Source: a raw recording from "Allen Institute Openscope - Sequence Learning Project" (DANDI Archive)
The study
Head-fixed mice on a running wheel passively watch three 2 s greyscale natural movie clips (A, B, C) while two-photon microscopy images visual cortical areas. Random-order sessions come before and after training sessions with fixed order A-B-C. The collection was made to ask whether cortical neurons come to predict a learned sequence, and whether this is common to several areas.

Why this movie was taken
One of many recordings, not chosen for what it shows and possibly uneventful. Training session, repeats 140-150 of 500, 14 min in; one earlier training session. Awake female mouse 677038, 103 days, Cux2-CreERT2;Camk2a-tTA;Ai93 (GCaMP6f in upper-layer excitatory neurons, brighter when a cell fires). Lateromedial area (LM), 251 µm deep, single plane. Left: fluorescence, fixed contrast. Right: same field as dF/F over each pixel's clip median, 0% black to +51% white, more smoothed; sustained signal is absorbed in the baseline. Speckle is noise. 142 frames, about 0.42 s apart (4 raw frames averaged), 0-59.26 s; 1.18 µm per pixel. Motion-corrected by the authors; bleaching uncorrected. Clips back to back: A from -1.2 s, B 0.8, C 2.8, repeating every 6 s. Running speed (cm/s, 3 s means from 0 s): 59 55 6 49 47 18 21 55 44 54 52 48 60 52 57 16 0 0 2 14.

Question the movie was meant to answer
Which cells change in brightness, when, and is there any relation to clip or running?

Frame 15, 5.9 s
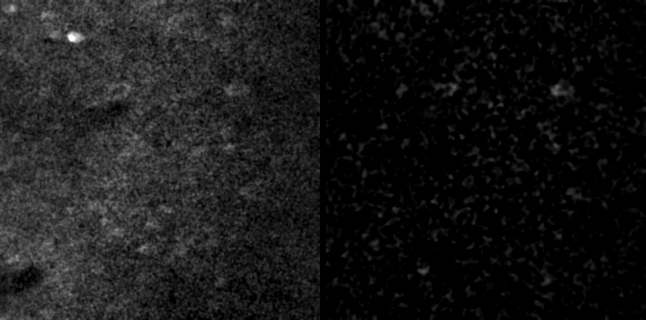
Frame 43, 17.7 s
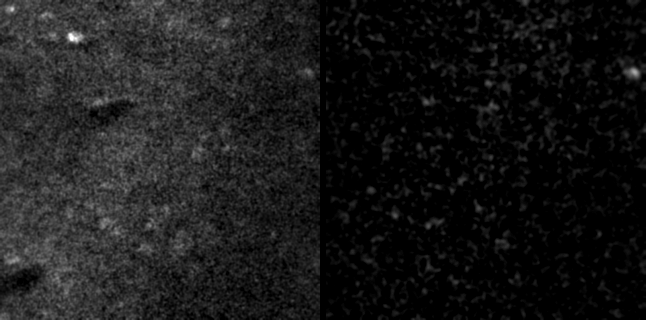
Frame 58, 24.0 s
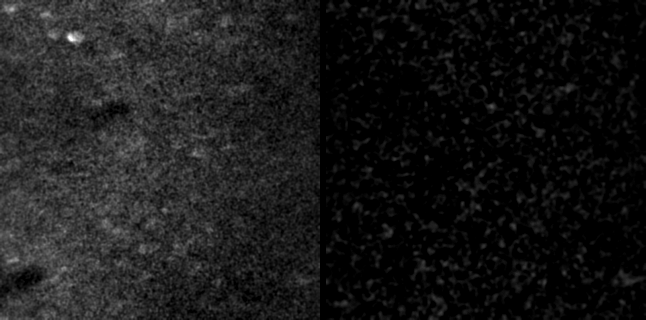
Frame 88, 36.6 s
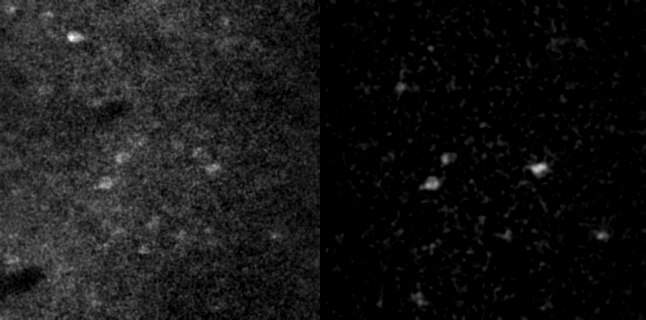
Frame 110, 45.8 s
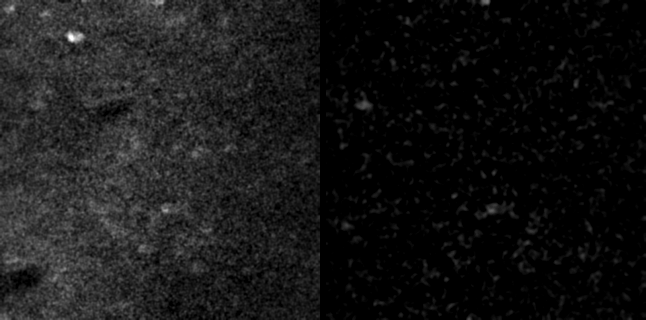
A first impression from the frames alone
Two whole cycles 24 s apart look like repeats of each other, while the cycles between mostly lack this set. Seen, partly from the notes: the cycle at about 11-17 s and the one at about 35-41 s recruit much the same chain. The same trio fires late in A (12.6 and 36.6 s), a lower cell near the A-to-B switch (13.0 and 37.0 s), the same left-side pair late in B (14.7 and 38.7 s), and the vessel soma late in C (16.4 and 40.3 s). The trio was absent at 18.5, 24.4 and 30.3 s. If real, skipped responses are not independent coin flips per cell: a slow network state may choose which version of the response runs for a whole 6 s cycle. Running differed (47 then 18 cm/s, against 60 then 52), so speed alone is a poor explanation. Caveats: the match was found after the fact, several 13-15 s events are weak, and the switch cell's two positions differ by about 9 µm, so it may be two cells.

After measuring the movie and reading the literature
Two film cycles look alike, probably by chance
In a mouse watching the same three short films over and over, two of nine full repeats shared 7 of the 25 cell responses seen in either, but four of those seven came at one moment and the likeness is not clearly beyond chance.

The test that would settle this, cycle similarity over all 500 repeats with pupil and eye position, cannot be run here. In the nine full cycles of this clip, most corrected tests of the reader's match do not reach 0.05.

The question is whether skipped responses to a repeated movie are decided cell by cell or by a state lasting a whole 6 s cycle. The events themselves are there. Three cells late in clip A, one at the A-to-B switch, two at the left late in B and the soma by the vessel late in C brighten at matching times in the cycles starting at 10.8 and 34.8 s. The switch cell is two neighbours, of which one fires in both cycles.

The likeness is partial: the cycles share 7 of the 25 responses seen in either. That is the most of any of 36 pairs. Against independent skips it gives p = 0.004 at one event threshold and 0.06-0.07 at its neighbours; allowing for these being the two busiest cycles, 0.013-0.016 and 0.11-0.12.

A cycle-long state should spread the match through the cycle. Four of the seven shared responses fall in one moment late in A. Outside it, three are shared against 1.1 expected, which is the ordinary best-of-many (p = 0.99 corrected), though one of these cells does fire only in these two cycles. Among 88 regions the reader did not name, none is shared. Weak states would be missed: two or three extra shared responses were detected in only 5-7% of runs.

The late-A group of four could be a brief joint response. Searching all moments and pairs gives 0.03-0.06 at one threshold, 0.28-0.47 at two others and about 0.10 without a threshold. One of three other training movies has a similar group at some thresholds only. In the same plane six days later (r 0.90) the group was all but silent over five full A presentations, but the mouse was still and the order random.

Motion correction, frame averaging and dF/F scaling are unlikely causes: the traces come from the fluorescence panel with local background removed, and shifts are at most 0.2 px, though the 12.6 s frame matches the mean least. Averaging four frames hides order within 0.42 s. The excerpt matters more: nine of 500 cycles, with the pair picked by eye.

Nearest in print is PMC8397750, sparse stochastic episodes to repeated movies; PMC4534383, PMC8376248 and PMC7018721 cover shared gain, recurring groups and near-independent variability. Nothing firmly new is left.

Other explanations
Taken as exclusive alternatives to the best explanation.
1. One brief co-activation of four cells late in A, repeated in 2 of 9 full cycles (shared input, eye position, pupil or small movement): about 35%. For: four cells within 1-2 frames, scan p = 0.03-0.06 at z>5. Against: scan p 0.28-0.47 at other thresholds, 0.09-0.11 threshold-free; trio1 fires strongly in c0 without the others passing threshold. Cause not testable here.
2. A slow network state choosing the version of the response for 6 s (reader): about 7%. For: seven shared units; left-upper cell, outside late A, also exclusive to c2 and c6. Against: outside late A p = 0.99 corrected; 0 shared events in 88 held-out ROIs; late-A count predicts later count only r = 0.24 over 9 cycles. Its proper test (500 repeats with pupil) could not be run.
3. Motion, focus or splice artefact: about 3%. Against: checks. For: lowest frame-to-mean correlation is at 12.6 s.
Running was not modelled; 47 then 18 against 60 then 52 cm/s makes speed alone a poor account (metadata). The switch-cell doubt is settled: two cells, one of which repeats.

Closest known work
Nearest: PMC8397750 (Xia 2021; opened, passages read). V1 neurons answer repeated natural movies with sparse, well-timed but stochastic episodes of about 0.6 s; the episode is the unit of week-to-week change. Same: sparse timed skipped responses. Differs: V1, weeks, 30 s movie; not joint skips within one trial. Left as new: only the unproven joint skipping in LM.
PMC4534383 (Lin 2015; opened): V1 trial variability shared through gain and offset. Same: joint skips would be a case. Differs: large populations in V1 of cats and mice.
PMC8376248 (Perez-Ortega 2021; opened): co-active L2/3 groups recur, tested against shifted surrogates. Same: recurring co-firing. Differs: no movie-locked cycle comparison in the passages read.
PMC7018721 (Yoshida 2020; opened): V1 cells with similar filters vary almost independently, median noise correlation 0.03. Favours independent skips. Differs: still natural images.
PMC12614811 (not opened; abstract): cat cortical state and response variability.

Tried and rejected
Residual similarity matrix: p_var 0.0005 and max-pair p 0.02, but its largest pair was c4-c5; c2-c6 ranked third, p 0.30 corrected. Event-weighted similarity: c2-c6 second, p 0.67 corrected. Block permutation by 1 s phase: p = 0.009-0.34 by threshold and block edge. The late-A-only p of 0.0015 is circular, since the window was chosen after seeing the cells; the scans in checks replace it. Matching cells into rec_16014639: r only 0.41, not used. Event thresholds, ROI thresholds and duplicate-removal radius were varied; only the event threshold changed the outcome. rec_16014986 was not opened.

